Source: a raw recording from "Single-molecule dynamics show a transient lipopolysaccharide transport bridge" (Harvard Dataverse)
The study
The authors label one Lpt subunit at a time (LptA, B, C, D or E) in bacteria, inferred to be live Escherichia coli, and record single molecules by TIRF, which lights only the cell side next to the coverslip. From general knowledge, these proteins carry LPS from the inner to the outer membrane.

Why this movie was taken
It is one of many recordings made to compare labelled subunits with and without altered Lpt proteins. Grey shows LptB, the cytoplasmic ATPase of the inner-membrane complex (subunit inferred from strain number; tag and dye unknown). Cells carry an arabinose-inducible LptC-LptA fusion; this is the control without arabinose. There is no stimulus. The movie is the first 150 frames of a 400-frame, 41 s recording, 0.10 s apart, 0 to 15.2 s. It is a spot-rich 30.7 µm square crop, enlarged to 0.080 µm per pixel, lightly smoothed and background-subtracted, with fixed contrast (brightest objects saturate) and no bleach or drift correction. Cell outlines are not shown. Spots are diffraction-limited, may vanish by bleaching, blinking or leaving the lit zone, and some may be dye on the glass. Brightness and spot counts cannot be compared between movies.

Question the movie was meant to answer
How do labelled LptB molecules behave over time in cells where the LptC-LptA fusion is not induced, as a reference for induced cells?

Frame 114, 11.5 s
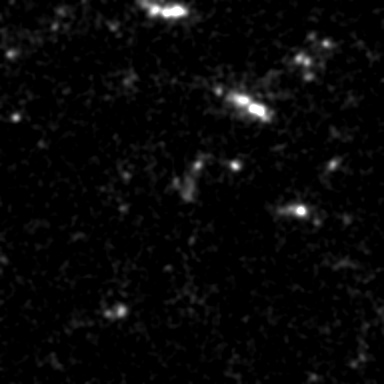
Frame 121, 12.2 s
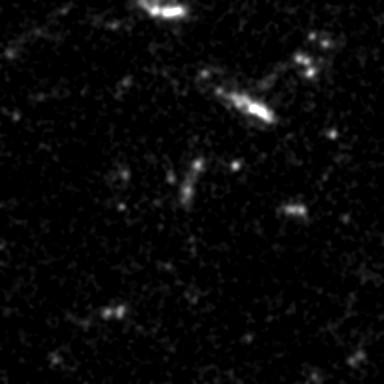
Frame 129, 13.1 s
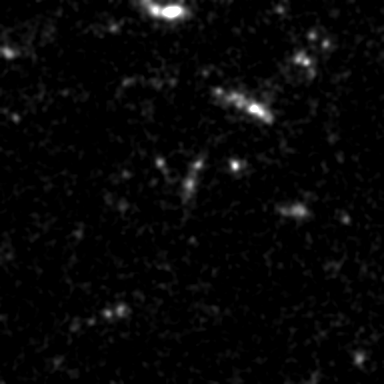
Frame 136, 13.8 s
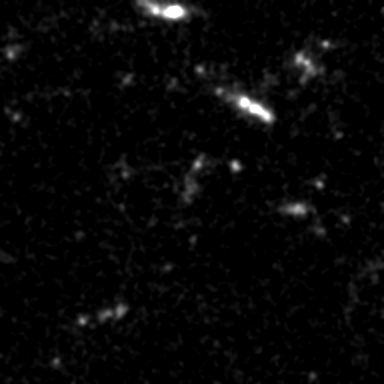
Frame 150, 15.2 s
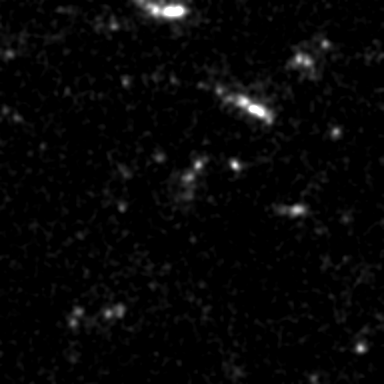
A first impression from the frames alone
A wandering LptB focus is followed in the same cell by a fully immobile one: a candidate capture event. Seen in frames: a faint focus shifts by a few tenths of a micrometre between 12.2 and 13.1 s. After a gap, a compact focus lies about 1 µm away and shows almost no movement at 14.3, 14.7 and 15.2 s. Earlier the same cell showed smears (3.5, 7.8, 9.9 s) and a focus held for about 0.6 s near 10.1 to 10.8 s. The notes recorded the final hold but did not connect it with the preceding motion. Inference: mobile LptB may have become anchored here, as joining a complete bridge would do. The gap means it may be a different molecule, or the same site coming out of a dark state.

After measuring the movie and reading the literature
LptB spot settles, but capture is unproven
In 1 bacterial cell a fluorescent LptB spot appears and then stays put for at least a second, but a 0.8-second blank and a second spot nearby mean we cannot say it is the molecule that was wandering before, or what, if anything, holds it.

The test the claim needs, one unbroken track from moving to held plus a marker for the bridge, is not possible here: the spot is missing for 0.8 s and the file has one colour. This is 1 event in 1 cell.

LptB is the cytoplasmic motor of the lipopolysaccharide transporter. A wandering spot that becomes fixed could be a complex joining a bridge. Both halves of the reported sequence are seen. From frame 111 to 129 a focus moves with rms steps of 221 nm. From 140 to 150 a focus stays within 14 and 25 nm, like a static spot at 18 and 23 nm. It lasts at least 1.1 s, cut off by the file.

Their link is not seen. The wandering phase contains two foci, the mover and a dim fixed spot present since the start; both are gone by frame 131. Brightness does not decide identity. The wandering focus is weaker (7,148) than the hold (11,475), but earlier moving bouts match it. The supposed earlier hold at 10.1-10.8 s was moving.

The processed excerpt limits the gap. Background subtraction and clipping hide about half of any diffuse light, so a fast molecule could have been present unseen. Against this, light outside the spot does not fall when the hold begins. The crop, TIRF projection and smoothing could not produce the stillness itself, but TIRF can make a molecule vanish and reappear.

Frame 139 hints at arrival by motion: a full-volume spot, broad and 154 nm off site. A simulated dye switching on at the site gave this in 0 of 88 amplitude-matched trials on gap frames, but in 32 of 272 over other quiet frames of the cell. The hint is weak.

Settling without a gap was seen in two other events: (325,43) in this movie, moving in frames 110-111 and fixed through 150, and one in another uninduced movie. A strict screen of six movies found a moving neighbour at 9 of 39 new holds, about 4 expected by chance, in uninduced (6 of 23) and induced (3 of 16) cells; ends of holds gave 7 of 65. The reported event was not flagged.

The likely account is that a labelled molecule came into view and was, or became, fixed. The anchor is untested. Switching between mobile and immobile states is established for PBP1b in E. coli (PMC9997658). The source paper could not be read, but its title and record make Lpt mobility its subject. I rate this an ordinary case of a known kind.

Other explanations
The first three are about identity and overlap in mechanism with the switch-on question above.
1. A different molecule from the wanderer, newly arrived (about 40%). For: both foci lost by frame 131, 0.8 s blank, several molecules in the cell. Against: volumes overlap with earlier moving bouts.
2. An already fixed molecule leaving a dark state (about 30%). For: one-frame rise; some new holds have no visible mover (30 of 39 in the strict screen); 32 of 272 simulated switch-ons look like frame 139. Against: 0 of 88 amplitude-matched trials on gap frames.
3. The same molecule, unseen for 0.8 s (about 25%). For: reachable at the measured steps (inference); clipping could hide a fast mover. Against: no track; outside light does not fall at arrival.
4. Dye or debris on the glass (about 5%). For: no cell outlines in this movie. Against: site lies within the area traced by mobile signal.
5. Drift or focus as the cause of the stillness: under 2%, static reference steady.
Other anchors (wall contact, crowding, inactive complex) are not excluded.

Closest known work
Nearest opened: PMC9997658 ExTrack: TIRF tracks of single PBP1b in E. coli switching between diffusive and immobile states, long immobile state about 0.5 s. Same kind of behaviour in the same envelope; different protein, continuous tracks and a statistical model. Left as new here: only that LptB shows a similar-looking stop, in two gap-free examples, with the source paper unread.
PMC5078992 (opened): PBP1A in mobile and immobile populations, switching model; different protein.
PMC12153297 (opened): B. subtilis flagellar basal bodies diffuse and are captured; different machine, organism and time scale.
PMC10842706 (source; tried, not readable): same system and data.
PMC11458178, PMC12498426 (opened): cite the source; no live tracking in passages read. PMC10794137, PMC12738788, PMC13742822 (opened): nothing relevant found.
PMC4276291 (abstract opening only): membrane diffusion in E. coli by FRAP and TIRF.

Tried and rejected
Drift as cause of the hold: rejected. My first reference coordinates were wrong (amplitude about 12), redone in a check.
Gap light as proof that no mover was present: I first read it so; the clipping estimate shows a full-brightness mover could be hidden, so I withdraw that.
Brightness matching: inconclusive.
Frame 139 as proof of motion: weakened by 32 of 272 look-alikes.
Loose screen: movers at 41 of 91 clean entries and 65 of 172 exits, background 8-34% per movie (totals by hand, exits as frequent as entries within jitter): no weight.
Strict screen: 9 of 39 entries against 3.95 expected at random times and 3.6 in the preceding 0.8 s; time-reversed (ends of holds) 7 of 65. A modest excess, with small numbers and a chosen rule; event strips show at least one flagged case, other5 (175,119), follows a bright object at the same place.
Remaining 250 frames not available.

